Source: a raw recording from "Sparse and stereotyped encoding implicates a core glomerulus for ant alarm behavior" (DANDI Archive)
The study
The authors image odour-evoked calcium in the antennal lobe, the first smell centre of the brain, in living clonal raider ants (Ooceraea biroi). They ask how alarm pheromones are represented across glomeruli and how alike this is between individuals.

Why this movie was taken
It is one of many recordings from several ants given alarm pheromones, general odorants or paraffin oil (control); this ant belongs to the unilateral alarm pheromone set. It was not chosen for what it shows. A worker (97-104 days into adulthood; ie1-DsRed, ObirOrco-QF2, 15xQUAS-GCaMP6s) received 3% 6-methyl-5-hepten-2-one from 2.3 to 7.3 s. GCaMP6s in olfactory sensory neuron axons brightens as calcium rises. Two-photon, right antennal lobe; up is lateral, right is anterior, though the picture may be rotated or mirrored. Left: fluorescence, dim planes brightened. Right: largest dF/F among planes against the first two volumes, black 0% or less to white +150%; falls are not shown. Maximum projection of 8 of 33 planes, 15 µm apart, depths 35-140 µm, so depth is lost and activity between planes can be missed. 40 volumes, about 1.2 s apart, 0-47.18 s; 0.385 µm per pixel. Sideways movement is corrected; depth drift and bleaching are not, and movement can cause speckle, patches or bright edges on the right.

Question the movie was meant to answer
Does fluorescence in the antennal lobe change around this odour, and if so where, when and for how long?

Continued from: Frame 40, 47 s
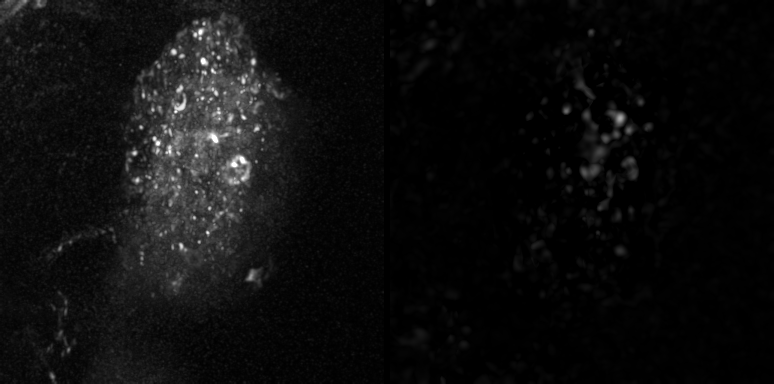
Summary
Olfactory sensory axons carry odour signals from the antenna to glomeruli, and GCaMP6s reports calcium in these inputs, not the output of projection neurons. Before odour, basal reporter fluorescence shows a densely packed lobe with a few bright-rimmed, probably single glomeruli. The ketone arrives from 2.3 to 7.3 s. Weak lateral patches appear at 4-5 s but nearly vanish by 6 s, while odour still flows. A compact anterior spot rises with them, persists and grows to 12 s, then collapses at 13 s.

The axons' apparent signal then rises and falls repeatedly. It strengthens from 8 to 12 s, with much of the lateral signal lost by 13 s. Broader rises occupy 15-24, 29-40 and 44-46 s, and collapse at 25, 41 and 47 s. Familiar places brighten each time, often with structures outside the lobe, and the lobe's fine texture departs from its starting state in step with them. Brain movement in depth, with some tilting or deformation, probably explains most of this. Local firing may contribute to patches that survive the collapses.

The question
The movie answers this only partly. Fluorescence changes, but no glomerulus shows a clear rise that starts with the ketone and outlasts it as a single event. The changes with suitable onset are the lateral patches, which last about two volumes, and the compact anterior spot. That spot is under 4 µm wide, smaller than a responding glomerulus, and rises and falls with the lateral bands throughout. For comparison, 48% 4-methyl-3-heptanone in the same ant lights a few rounded glomeruli by 5-7 s, some for tens of seconds, so this lobe can show a clean response. In clonal raider ants generally, alarm pheromones activate only a few of about 500 glomeruli (PMC11265976). The strongest rises here come long after odour, at 35-36 s, and the abrupt losses at 25, 41 and 47 s suit movement better than calcium clearance. I therefore cannot assign a reliable location or duration to an odour response. A weak, masked or unsampled one remains possible, and this single trial includes no paraffin oil control.

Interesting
1. The lobe's apparent signal collapses within one volume several times, at irregular intervals, after rises that are sometimes gradual and sometimes, as at 17 s, just as abrupt. Muscle contraction, gut movement or haemolymph pumping could displace the brain this way. I am fairly confident of displacement, but not of its cause. Filming the body while imaging a calcium-insensitive marker in the same axons would test it.

2. Parts of the lobe change in opposite directions at 22-24 s, and outside fibres do not always follow. The brain may deform locally, perhaps pulled by nerves, tracheae or muscle. My confidence is moderate. Fast, finely spaced volumes with structural landmarks could map the strain.

3. The bright-rimmed glomerulus dims during the odour, then brightens slowly, and is about a fifth brighter relative to the lobe at 25-28, 41 and 47 s, when the tissue is nearest its starting state. A second trial of this ketone in this ant, and rounded glomeruli in a similar place in two other ants, also brighten, but that place dims with 4-methyl-3-heptanone. A slow, prolonged input is possible; so is slow settling in depth, and the glomeruli may not be the same one. Confidence is low. Paraffin oil trials with depth tracked, before and after silencing the antennal nerve, would separate these.

